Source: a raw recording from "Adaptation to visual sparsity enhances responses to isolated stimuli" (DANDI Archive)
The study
The authors image genetically targeted neurons of the motion-vision pathways in the optic lobe of living, head-fixed flies by two-photon microscopy while the fly views light and dark patterns. They ask how these neurons adapt to sparsity, that is, whether contrast changes are rare and isolated or dense.

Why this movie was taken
It is one recording of many across cell types, not chosen for what it shows; it may be uneventful. Mi1 neurons (ON-pathway medulla cells; R19F01 driver) of a female, 2-7 days old, express GCaMP6f (brighter = more calcium). One plane is shown. Top: fluorescence. Bottom: change from each pixel's median in the clip (grey none, white brighter, black dimmer). The clip is the first 59.69 s of a 15 min recording: 195 frames, each averaging 4 raw frames, about 0.31 s apart at the stated 13 frames/s (the file also gives 3). Background was subtracted and the images smoothed. Stimulus identity and times, and the scale, are not recorded. Speckle is photon noise; paired black and white edges may be tissue motion; faint stripes may be stray stimulus light.

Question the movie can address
Does calcium in Mi1 neurons change during this minute, and if so, when and where in the field?

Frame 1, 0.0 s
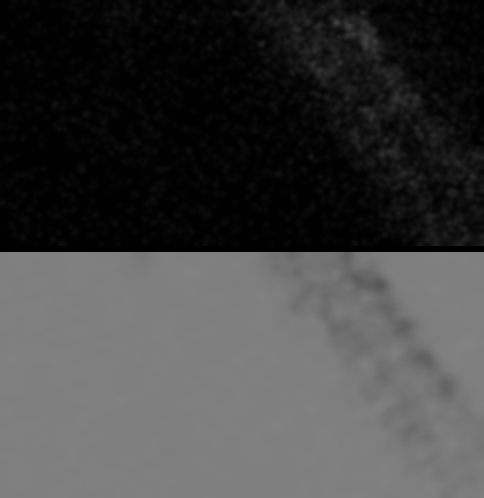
Mi1 neurons sit in the medulla, one per column, so together they map the fly's view across the tissue. From other work, the lamina neuron L1 is a major input. Light reduces L1's inhibitory glutamate release, so Mi1 depolarises to brightening and calcium enters its arbors. GABA acting through Rdl also shapes this response, and Mi1 still responds when it alone loses the glutamate receptor GluClα, so relief from L1 is only part of the route [PMC6845231]. Mi1's cholinergic output reaches T4, the first direction-selective ON cells [PMC6338461]. The experiment probes how this ON signal adapts when contrast changes are rare or dense; GCaMP6f reports the calcium, slower than voltage.

The labelled Mi1 processes form an oblique band of two roughly parallel strata with dimmer neuropil between. These are probably two of the medulla layers where Mi1 arborises (M1, M5 and M9-10), but the frame does not say which. The tissue beside the band is nearly unlabelled.

Mi1 calcium appears to start low: both strata are dim and lie below their median for the clip, most strongly in a row of separate patches along one edge, which may be arbors of neighbouring columns. Because the decrease spans the band without paired bright edges, a shared low-activity state, such as darkness or the period before stimulation, fits better than sideways movement. A focus shift could also dim everything, and one frame cannot exclude it.

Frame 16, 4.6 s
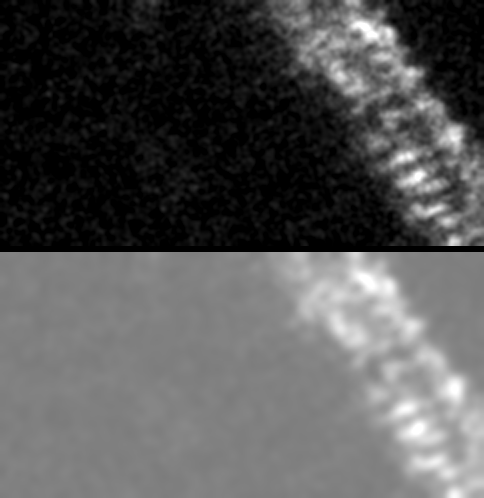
Mi1 neurons first respond in separate small groups of columns, then nearly all together when the stimulus light comes on. By 0.6 s calcium has risen near one end of the band and in a mid-band arc crossing both strata. The arc fades by 1.5 s, returns at 3.1 s with patches farther along the band, and is weak again by 3.7 s. Because both strata light up together, the patches are probably arbors of the same Mi1 cells in different layers, each group reporting brightening at its own point in visual space.

At 4.0 s the background of the whole field steps up partway down the scan, probably stray light from a screen-wide brightening. Mi1 fluorescence then rises about fourfold, reaching its peak at 4.6 s along the whole visible band, with column-like bars. A wide ON step driving many columns at once is the likely cause. The stray light itself is only a few per cent of the rise, and the earlier patchy responses came without any such step, so their brightening was probably local or dimmer.

The separate on-off timing of columns makes a focus shift an unlikely main explanation, and the low start was brief.

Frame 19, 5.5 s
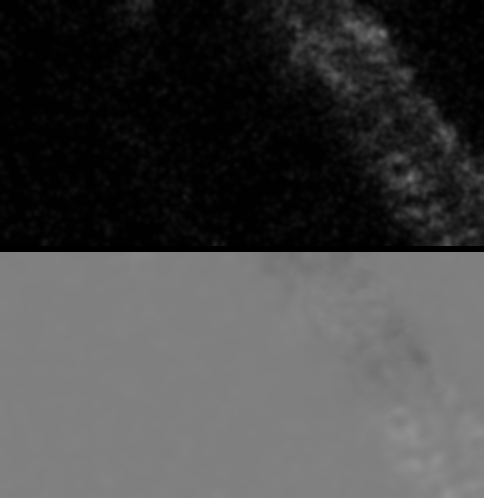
Mi1 neurons now return from the widespread response to near baseline in just under a second, and the fall begins while the light is still on. At 4.9 s the raised background shows the light persisting, yet band fluorescence is already about 30% below its 4.6 s peak; the light is gone by 5.2 s and calcium keeps falling. The drop is uneven. Mid-band columns are already near their median at 5.2 s, while groups toward both ends remain raised. By 5.5 s one end has also reached its median, parts of the mid-band lie slightly below it, and the other end keeps a weak excess.

The early fall fits a transient ON response to maintained light. In other work Mi1 calcium peaks at a 5 s ON step and decays to a plateau within 2 s [PMC6845231]. Darkening after about 5 s, which restores L1 glutamate release, probably completes the fall, while pumps and buffers clear the arbors. The fall includes GCaMP6f's own decay, so voltage probably recovered sooner.

The background is far too weak to set the size of the peak, and it cannot explain the uneven recovery between columns.

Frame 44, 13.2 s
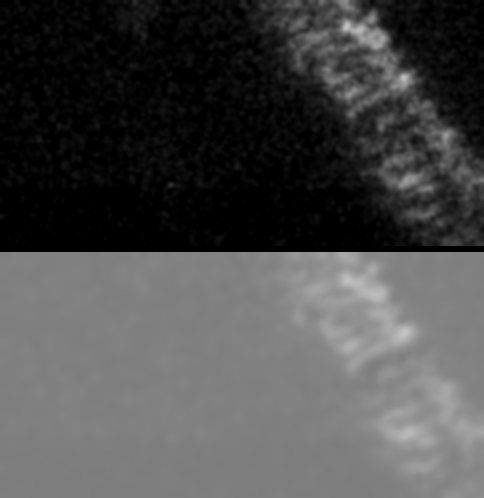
Mi1 neurons cycle between low and high calcium in step with a regular light rhythm. The background steps up at about 6.2, 8.3, 10.2 and 12.0 s and down roughly a second later each time, so a brightening spanning the field probably recurs every 2 s. Calcium peaks along the whole band 0.3-0.6 s after each step and then falls, so much of the band is below its median at 8.0 and 12.0 s. The four peaks differ by less than 10%, so these columns show no clear adaptation over this short train.

Columns still recover unevenly. At 9.2 s both ends lead a weaker mid-band, and at 13.2 s raised mid-band columns form bars crossing both strata beside a dimmer gap. The same bars reappear in place, so these are probably the same columns driven repeatedly.

The light and the calcium can be told apart. At 12.0 s the background steps up partway down the scan while Mi1 is still low, and at 9.2 and 13.2 s it steps down while arbors remain bright. Mi1 calcium therefore follows brightening with a lag and outlasts it, as an ON response reported through slow GCaMP6f decay would.

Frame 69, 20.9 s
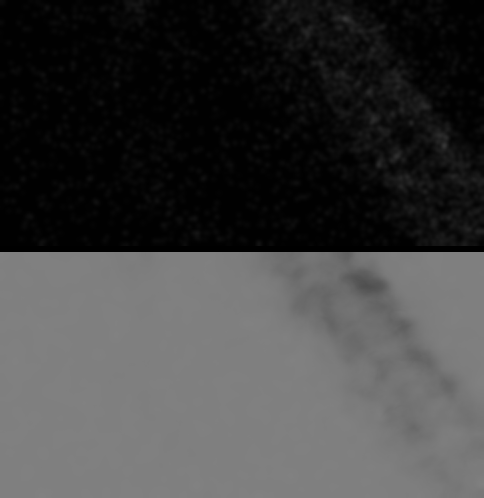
Mi1 neurons respond strongly twice more, then enter a quiet spell when the light pulses stop. The background steps up at about 14.2 and 16.3 s, and calcium peaks along the whole band at 14.5 and 16.6 s. At 15.7 s mid-band columns are below their median while columns near one end stay raised and the other end keeps a weak excess, much like the uneven fall near 5.2 s. The same column bars are still active at 17.2 s, when the last pulse ends. By 18.5 s both strata are low throughout, and fluorescence settles to a flat level that holds to 20.9 s.

These arbors now show little more than resting GCaMP6f signal, and the deepest deficits lie along the edge that was low at 0 s, supporting a recurring low-activity state. Because the last pulse drove the columns as strongly as the earlier ones, gradual adaptation is an unlikely cause. The rest follows the end of the pulses within about a second, so the drive has probably stopped, leaving the inhibition that holds Mi1 down in darkness. The band keeps its position, arguing against sideways movement.

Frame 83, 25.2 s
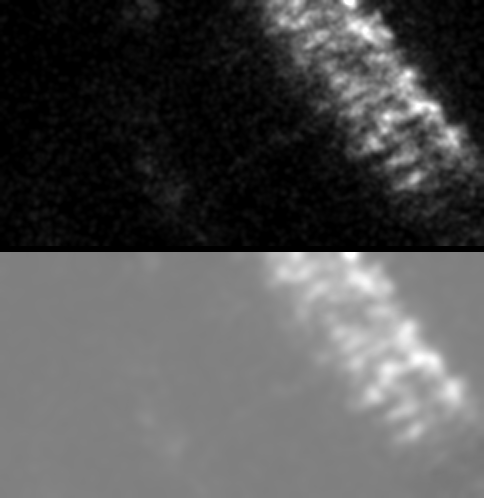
Mi1 neurons stay quiet until 23.1 s, then resume responding column group by column group. At 23.7 s, calcium is raised in two separate groups, each spanning both strata, while the columns between them and beyond remain near or below their median. By 24.6 s the intervening columns have joined, and at 25.2 s most of the band is strongly active, with sharp column-like bars; columns at one end rise only slightly.

This patchy start suggests that brightening relieved L1 inhibition at some points in visual space first, then at most others, rather than through one uniform flash. After at least 4.6 s of low activity the columns respond readily, so the pause was probably a loss of drive. Whether rest increased their gain cannot be judged without the stimulus.

A thin process leaving the band also brightens, with a faint patch deeper in the neighbouring tissue. It is possibly a Mi1 axon heading to another layer, so that tissue is sparsely labelled rather than empty.

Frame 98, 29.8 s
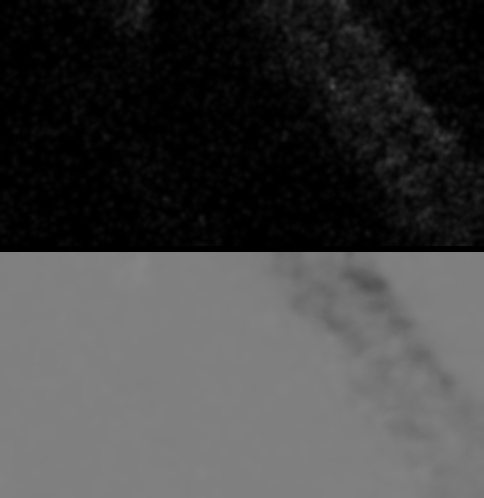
Mi1 columns now hold high calcium for about four seconds, and activity travels along the band before they fall back to rest. Recruitment that had started mid-band advances column by column and reaches the last end at about 26.3 s, with sharp bars spanning both strata, so those columns were driven later rather than being unresponsive. From about 26.5 s columns at the opposite end rise a second time, and this rise passes into the mid-band by 27.3 s. Calcium then drops quickly: by 28.9 s the opposite end is below its median while mid-band columns remain raised, and by 29.8 s the whole band is low.

Two ordered rises fit brightenings moving across visual space, such as edges, better than one sustained relief from L1 inhibition. Both run toward or past the mid-band from different sides, so they do not fit one simple sweep. Slow GCaMP6f decay probably joins them into a plateau.

The neighbouring tissue holds two different sources. A faint line beyond the band rises and falls with the band and its thin processes, so it may be another layer of the same Mi1 cells. A compact patch instead jumps at 26.8 s and stays raised at 29.8 s, so it may be another cell type or Mi1 columns outside this plane.

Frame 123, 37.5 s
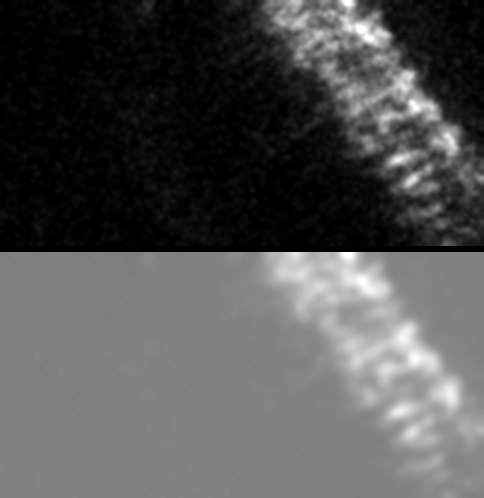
Most Mi1 columns rest for about five seconds while small groups respond alone, then nearly all are recruited within about two. Calcium sinks slightly further by 32.3 s, as expected if entry has stopped and the last of the indicator signal is clearing. At 33.2 s one small group at the late-responding end lights up as a bar crossing both strata, to about three times its resting signal, while its neighbours stay low. It fades by 34.2 s and flickers again at 34.5 s. From 35.1 to 35.7 s a separate group near the opposite end responds alone. Isolated brightenings at different points in visual space are the likely cause, so the low state is not a block on Mi1 responses everywhere.

By 36.3 s calcium is moderately raised toward both ends, with a weaker mid-band, and by 37.5 s nearly all columns are strongly active. The end that fired first is now among the weakest, so activity there follows its own timing, probably its own local input.

The thin process leaving the band and the faint line beyond it brighten with these columns, as a shared Mi1 origin predicts. The compact patch stays near rest, suggesting that it does not simply follow them.

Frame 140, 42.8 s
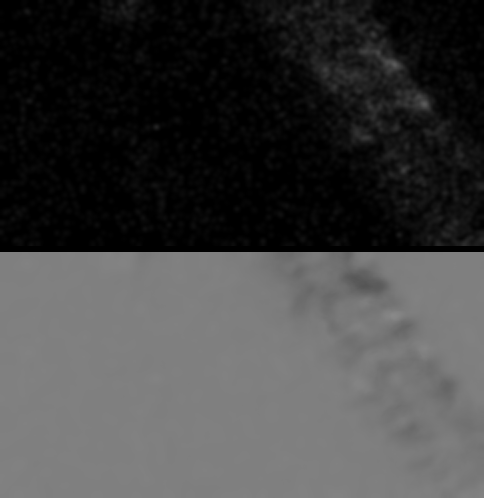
Mi1 columns stay active together for at least two and a half seconds, and a second rise then travels along the band before they rest. The end that was weak at 37.5 s fills in by 39.4 s with sharp bars across both strata, while the opposite end weakens. From about 38.9 s a rise passes in order from columns near that late end through the mid-band, reaching the opposite end at about 39.8 s. It crosses roughly three quarters of the visible band in under a second. A brightening moving across visual space, such as an edge, would do this; steady relief from L1 inhibition would not.

By 40.9 s calcium has fallen close to the median nearly everywhere. At 41.8 s one mid-band group responds alone across both strata, and at 42.2 s the next group toward the opposite end brightens too. Their sharp borders follow the column axis, so stray light is an unlikely cause. These are different columns from the earlier isolated groups, so local responses are not peculiar to one site. By 42.8 s only a trace remains, probably GCaMP6f still decaying.

The compact patch rises only at 40.3 s, as the band is falling, and is back at rest by 42.8 s. Its late timing again suggests a different viewing point or a separate source.

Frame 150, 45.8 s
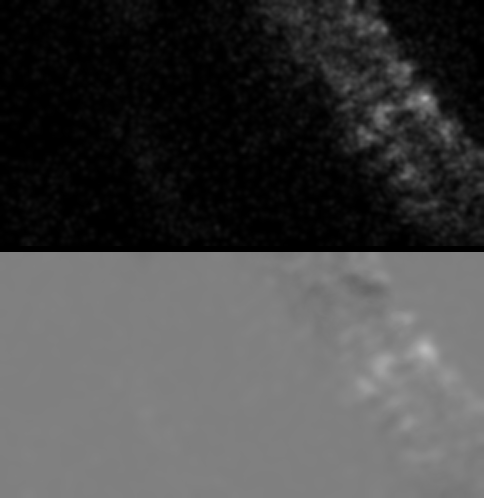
Most Mi1 columns rest for about two seconds, then mid-band columns switch on within a single 0.3 s sample. The trace left at 42.8 s clears by 43.7 s, as expected if calcium entry has stopped and GCaMP6f is unbinding its calcium. At 44.0 s a small group at one extreme end of the band rises to about twice its resting signal while all other columns stay low; it is fading at 44.3 s and largely gone by 44.9 s. This is probably another isolated local brightening, though only part of the group lies in view.

At 45.5 s the whole band is still low, but by 45.8 s mid-band arbors are strongly active in both strata. Columns toward the opposite end climb only to about their median, some remaining below it. Inhibition was therefore probably relieved more strongly, or earlier, in the mid-band's part of visual space.

The faint line beyond the band begins to rise with these columns, while the compact patch is still at rest, again favouring a separate source for the patch.

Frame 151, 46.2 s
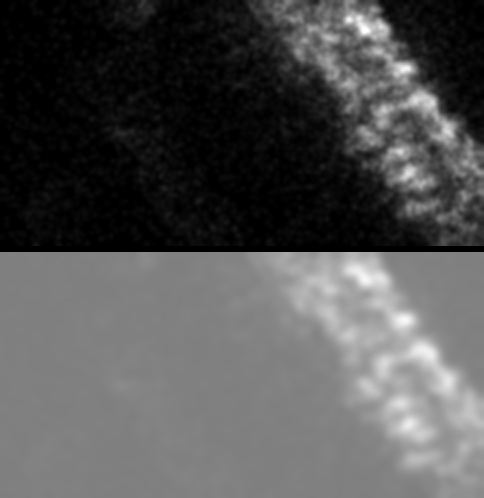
Mi1 columns outside the mid-band now join within a single 0.3 s sample, turning a partial response into one that covers the whole visible band. The end whose columns sat at or below their median at 45.8 s now has some of the strongest calcium, and the opposite end rises too, with sharp bars. Both strata brighten together, while the mid-band columns that led keep climbing.

Because the late columns have caught up so fully, the mid-band's lead was probably mostly earlier timing rather than stronger drive. Inhibition was probably relieved across most of this part of visual space within a fraction of a second. The rise spreads from the mid-band toward both ends, which a single edge running along the band would not do, but one sample cannot separate staggered local brightenings from fast-moving edges. The rise is quicker than the earlier falls, as expected from GCaMP6f, which binds calcium faster than it releases it.

The background shows no light step like those of the earlier pulses, so stray light cannot explain the rise. The faint line and the compact patch beyond the band brighten modestly with it.

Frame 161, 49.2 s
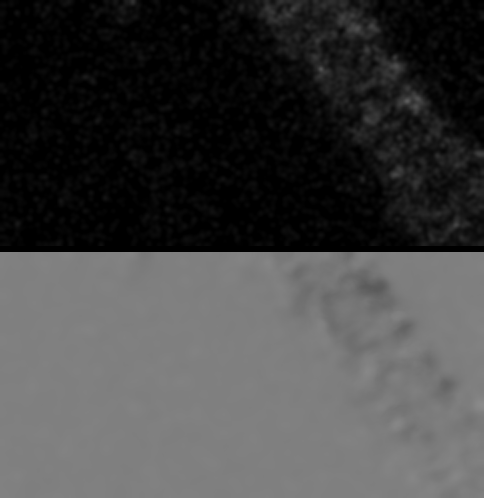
Mi1 columns stop acting together: each part of the band falls on its own schedule, one end is driven again, and then all return to rest. By 46.8 s calcium has dropped between the late-joining end and the mid-band, while that end stays high and the opposite end gains sharp bars. The late-joining end then sinks to about its median by 47.7 s, but recovers in both strata at 48.3 s as the opposite end weakens. Decay of GCaMP6f cannot produce this second rise, so calcium entered again, probably because another local brightening relieved L1 inhibition there. This supports repeated local drive over one sustained brightening or one passing edge.

From 48.3 s nearly all columns fall together, and by 49.2 s they are at or slightly below their median. Shared loss of drive is likely, perhaps through darkening. Paired light and dark edges suggest a slight tissue shift, so the small remaining differences between columns mean little.

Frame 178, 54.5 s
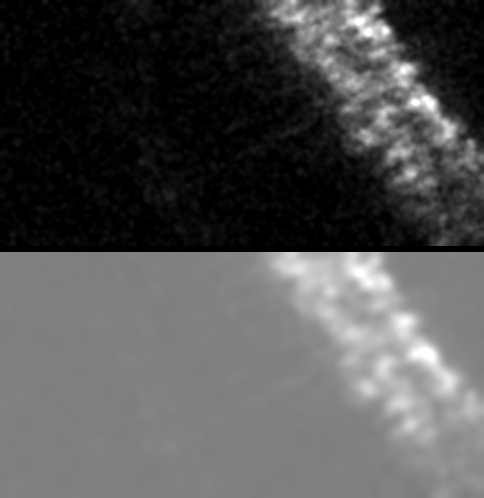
Mi1 columns rest together for at least three seconds, then are recruited again in separate groups that merge within about a second. Calcium settles a little lower after 49.2 s and stays flat below the median in both strata through 52.9 s, so entry has probably stopped while inhibition holds.

By 53.5 s three groups are active, one at an end of the band, one mid-band and one farther along, each spanning both strata, while the columns between them are only near their median. By 54.5 s those gaps have filled and most columns are strongly active, but the extreme end beyond the third group rises only weakly. The first sites appear together, which fits separate local brightenings. From the mid-band group, however, strong activity then advances in order toward the weak end, much as it did from 23.7 s, so a brightening that moves across visual space probably contributes. The strong response shows no obvious fatigue.

The thin process leaving the band faintly reappears, and the faint line beyond it rises too, supporting a Mi1 origin for both. The compact patch is still near rest.

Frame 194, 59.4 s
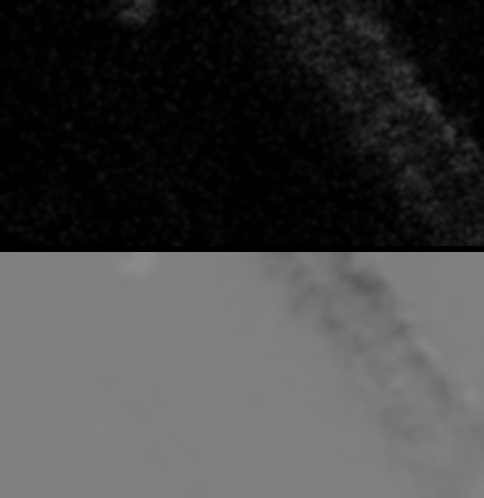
Mi1 columns stay active for at least four seconds, with activity travelling along the band twice before all return to rest. The recruitment that was advancing at 54.5 s reaches the lagging end at about 55.2 s; that end is strongly active by 55.4 s, and by 56.0 s it leads as the opposite end weakens. A second rise then starts at the opposite end near 57.0 s and passes in order to the mid-band by 57.6 s, while the lagging end falls to near its median. A second rise requires fresh calcium entry, and its orderly progress over half the visible band in about 0.6 s suggests an edge moving across visual space. It stops at a sharp border crossing both strata, so it did not brighten the columns beyond. By 59.4 s nearly the whole band is below its median, resembling earlier rests.

At 55.4 s a thin bright neurite bridges the strata, strengthening the idea that one Mi1 cell supplies both.

The compact patch rises from 57.5 s and outlasts the band again, so its source is either another cell type or Mi1 columns outside view. Over this minute, Mi1 calcium repeatedly rises and falls without obvious decline, though adaptation to sparsity cannot be judged without the stimulus identity.

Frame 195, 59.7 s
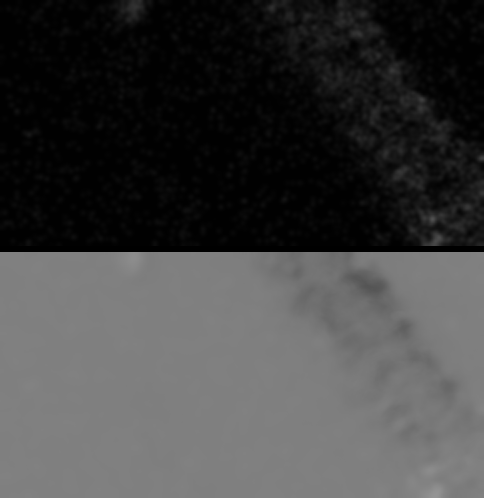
Most Mi1 columns remain at rest, but calcium begins to rise in a small group at the extreme end of the band, within a single 0.3 s sample. The rise is clearest in the stratum facing the sparsely labelled tissue, where two spots exceed their median, with only a weak excess toward the other stratum. Columns elsewhere stay below their median, so this is probably a local brightening relieving L1 inhibition at one point in visual space. The clip ends here, so it could be an isolated response, like those at 33.8 and 44.3 s, or the start of another recruitment along the band.

The band also shifts slightly, and the paired edges present at 59.4 s largely disappear. Movement could have carried an already active arbor into view, but new calcium entry is more likely because no matching dark edge accompanies the spots.

The neighbouring patch is still raised, again out of step with most of these columns.

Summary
Mi1 neurons carry ON signals through the medulla, with one cell per column. From other work, brightening lowers L1's inhibitory glutamate release, and GABA signalling contributes too [PMC6845231]; Mi1 depolarises, calcium enters its arbors and T4 receives more excitation. GCaMP6f reports that calcium with a lag.

In this minute the columns alternated between shared rest and broad activity, in two styles. After small patchy responses from 0 to 4 s, seven light pulses about 2 s apart, visible as background steps from 4.0 to 17.2 s, each drove the whole band together. Calcium peaked 0.3-0.6 s after each step, fell even while the light stayed on, and peak size changed little. The columns then rested until 23.1 s. Four slower episodes followed without background steps, with broad activity at about 24-28, 36-40, 45.8-48.3 and 53.5-58 s. Within these, columns joined and left in order along the band, and many rose twice. Small groups responded alone at about 33.2, 35.4, 41.8 and 44.0 s, and another began to rise at 59.7 s. Changing brightness is the likely cause: wide pulses first, then probably local or moving patterns.

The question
The movie clearly answers whether, when and where fluorescence changes, and calcium is the best explanation. Mi1 signal rises repeatedly along the visible band and in both strata: 37.5 s shows strong activity with column-like bars, whereas 0, 20.9 and 49.2 s show rest. At 59.7 s a small end group rises while most columns stay low. Stray light adds only a few per cent to the pulse responses. Column-specific timing argues against focus shift as the main cause, though small tissue shifts may alter amplitudes. In another fly of this dataset, L5 neurons became active in the same four later windows after the same seven pulses, so the timing is probably set by the stimulus rather than by spontaneous activity. Times depend on the stated frame rate. What the later patterns were, and whether Mi1 adapts to sparsity, remain unanswered.

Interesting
1. Small column groups respond alone during rest (33.2, 35.4, 41.8, 44.0 s). Local brightening is probable, but spontaneous activity is possible. I am confident of the local rises and moderately confident of their cause. Mapping receptive fields, then recording in darkness, would separate these.

2. Activity travels along the band within episodes. A rise runs from near one end to the other between about 38.9 and 39.8 s, and another runs the opposite way, from that other end to the mid-band, between about 57.0 and 57.6 s. The late-joining end also falls by 47.7 s and rises again at 48.3 s. These need fresh calcium entry, so a broad episode probably contains several moving or local drives. I am fairly confident. Faster imaging with logged stimuli would test it.

3. The neighbouring tissue holds two sources. A faint line beyond the band follows the band's calcium closely, and is probably another layer of the same cells. A compact patch answers the pulses weakly but peaks as the band is falling near 40.6 s, and is still raised at 29.8 and 59.7 s. It could be another labelled cell type, or Mi1 arbors or a cell body viewing another point in space. I am confident of the mismatch but not of its source. Volume imaging, single-cell labelling and receptive-field mapping of the patch would identify it.

